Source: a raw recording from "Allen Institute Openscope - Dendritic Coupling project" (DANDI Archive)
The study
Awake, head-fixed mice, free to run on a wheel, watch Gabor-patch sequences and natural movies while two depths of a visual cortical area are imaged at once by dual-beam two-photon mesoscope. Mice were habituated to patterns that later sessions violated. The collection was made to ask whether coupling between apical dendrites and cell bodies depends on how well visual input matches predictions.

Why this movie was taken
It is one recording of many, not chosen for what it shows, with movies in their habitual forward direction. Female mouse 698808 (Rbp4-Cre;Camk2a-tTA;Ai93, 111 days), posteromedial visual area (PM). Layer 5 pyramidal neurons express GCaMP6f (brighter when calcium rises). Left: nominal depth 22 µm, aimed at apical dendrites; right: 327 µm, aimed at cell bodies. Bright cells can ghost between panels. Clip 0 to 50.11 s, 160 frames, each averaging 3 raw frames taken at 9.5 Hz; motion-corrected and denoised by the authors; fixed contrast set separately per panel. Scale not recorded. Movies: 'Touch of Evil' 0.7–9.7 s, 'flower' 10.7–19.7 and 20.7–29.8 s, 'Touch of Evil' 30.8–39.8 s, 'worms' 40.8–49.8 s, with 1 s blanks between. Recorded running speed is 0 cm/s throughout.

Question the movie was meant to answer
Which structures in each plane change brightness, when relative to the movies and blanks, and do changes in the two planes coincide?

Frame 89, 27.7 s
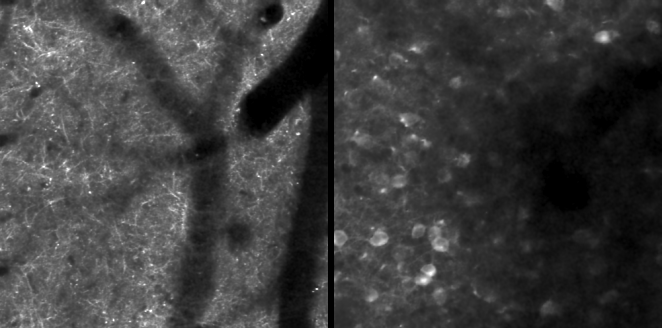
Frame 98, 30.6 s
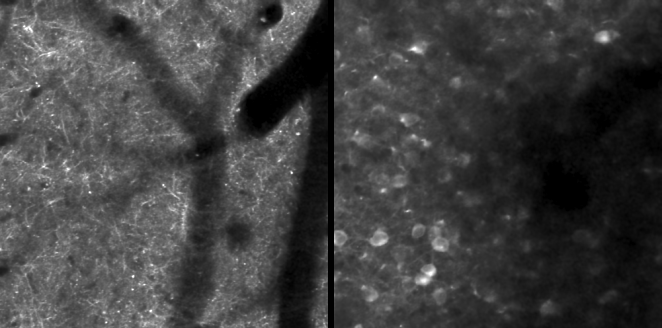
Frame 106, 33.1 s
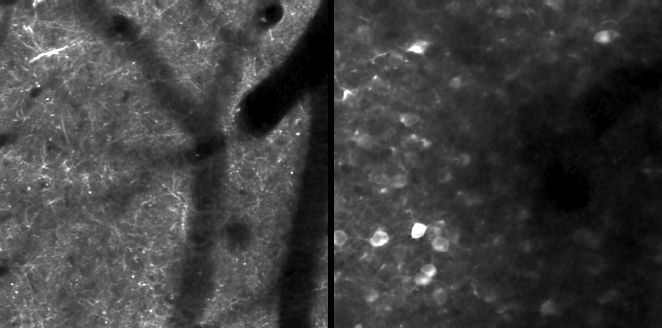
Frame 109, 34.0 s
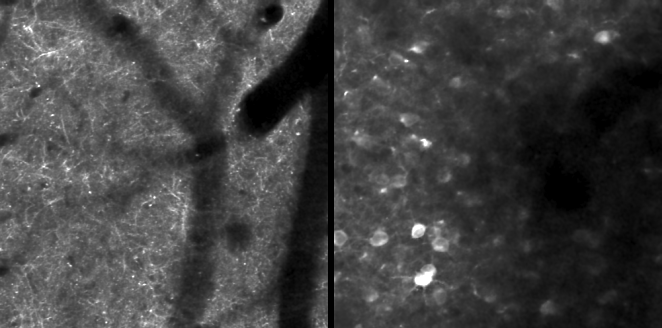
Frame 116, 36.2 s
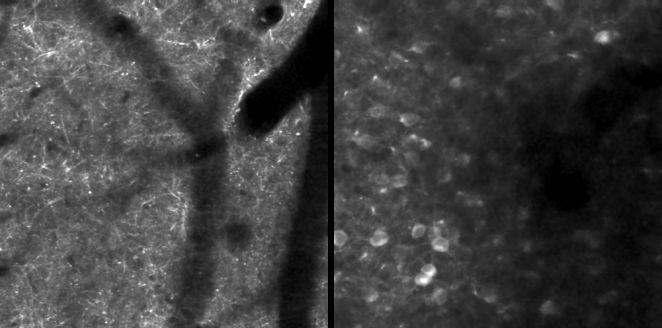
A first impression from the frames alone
A dendritic spot may light about two seconds before the soma it appears to join. Seen: in the blank at 29.9–30.6 s a short bright dash appears above this soma while the soma stays near rest. It is weaker but still faintly visible at 31.2 and 32.8 s. At 33.1 s, when the soma saturates, a thin process from its upper margin reaches the same place. Inference: part of this cell's own dendrite may have held calcium (local synaptic input or a local spike) before the soma burst. Alternatives: a bouton or dendrite of another cell crossing there, or a small depth shift. The notes describe the process at 33.1 s but not the earlier dash.

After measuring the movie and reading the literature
Bright dash precedes one burst; its owner unclear
A short bright thread touching a process of one neuron lit about 2.5 seconds before that neuron fired, but across three recordings of the same place it lit before only 3 of 6 firing onsets and brightened at none of them, so it may be this neuron's own branch or another cell's.

What failed or is missing comes first. That this dash predicts its soma is not established: 3 of 6 soma onsets in three movies follow dash activity, against 50 of 262 for other cells (P = 0.09). Who owns the dash could not be tested, for want of a z-stack and full-rate traces.

What is seen is clear. A quiet layer 5 cell in PM bursts at 32.15 s. A dash about 8 pixels long just above it passes 10 SD at 29.3 s, peaks at 29.6 and 30.6 s, stays raised until the burst, and is back near baseline at 34.0 s while the soma is still bright. The onset is in the last half second of the 'flower' movie, not in the blank as first described. Lateral drift, crosstalk and saturation do not explain it. Each frame averages three raw frames and the data were denoised in time. That can blur timing, but the dash is brighter before the burst than during it, so it is not burst signal leaking back. A 50 s excerpt gives only one burst of this cell in this movie; depth motion cannot be excluded.

Evidence that the dash belongs to this cell: the soma's process meets its right end. Before the burst, a dim ridge lies on that process and grows from 0.013 to 0.021, absent on three reflected control curves, with the soma near rest. The dash also steps up at frames 105 and 106.

Evidence against: the dash steps up at 0 of 6 soma onsets. In the main movie it falls at the first jump, though its own decay could hide a small rise. Four days earlier the same dash has three episodes of its own, two of them with the soma at rest and one after a small soma event, and does not brighten in three large bursts. The pre-burst ridge does not repeat there in two of three dash episodes and is at the null limit in the third, but the process is dim in that plane, so that test is weak. In the earlier movies the dash continues leftward.

I lean slightly to another cell's neurite (about 50%) over a locally driven branch of this cell (about 40%). Local synaptic input or a dendritic spike is untested. The nearest paper opened, PMC6821494, reports rare dendritic events without soma events; PMC6974354 warns that overlapping neurites mimic them. What remains new is one unowned instance at the soma plane of PM. No paper on this dataset was found.

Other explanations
Rival 1 (about 40%): a branch of this cell, locally driven and poorly filled by the soma's spikes. For: pre-burst ridge, 4 null SD in f95-98 and larger in f99-102, absent on three reflected control curves; contact; steps at f105 and f106. Against: 0 of 6 onset responses; the ridge in the earlier movie is absent in 2 of 3 dash episodes (-0.005, -0.002) and at the null limit in the third (0.0064 against 0.0065).
Rival 2 (about 10%, can overlap either): activity in the dash truly predicts this soma. For: 3 of 4 large bursts preceded, circular-shift p = 0.012, test chosen after looking. Against: 3 of 6 by the uniform rule (P = 0.09); each of the two movies tested has three other cells preceded in at least two thirds of onsets.
Rival 3 (5% or less): drift, crosstalk or temporal denoising leak. Against: shift 0.1 px or less, left panel flat, dash brighter before the burst than in it. A leak into the process ridge would have to lift the soma first; soma -0.003 in f95-98 makes that unlikely, but the +0.020 in f99-102 leaves a little room for it in that window.

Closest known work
Nearest: PMC6821494 (opened). Same: rare dendritic events without detectable soma or trunk events. Differs: ownership reconstructed, L2/3 dendrites and L5 tuft of motor cortex, and independent activity often outlasted a global event, whereas here it comes first. Left as new: only this one instance at the soma plane in PM, owner unknown.
PMC6974354 (opened; V1 layer 5): branch-specific events under 3%, and a warning that overlapping dendrites of other neurons can mimic local events.
PMC8979587 (opened): some L2/3 branches show no calcium from back-propagating spikes without synaptic input; a mechanism for rival 1, other cell type.
PMC12483510 (opened) cites Sheffield et al. 2017 for local dendritic activity preceding CA1 place-field formation; that work was not opened.
PMC10860604 (opened): sibling project, no such event in passages read.
PMC10192216 (not opened; abstract): sibling dataset paper.

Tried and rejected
Lateral drift, left-to-right crosstalk and saturation rejected. Circular-shift precedence nominally positive (p = 0.012) but post hoc and weakened by uniform rules and other cells. A random point 8-26 px away has an 18% chance of a small event starting in the preceding frames. Search for an owner: best other deep correlation 0.58 (main) and 0.68 (rec_15985739), at different places; left-panel peaks reach 0.74 (main) and 0.80 (rec_15985739), small, scattered and at different places, so no owner identified. The vertical neurite above is not co-active (r = 0.35, -0.03); its flare at f39-44 may contribute to the f44 episode. First script failed on import. Folder other3 was visible and displayed in a check but not opened by me or used as evidence.

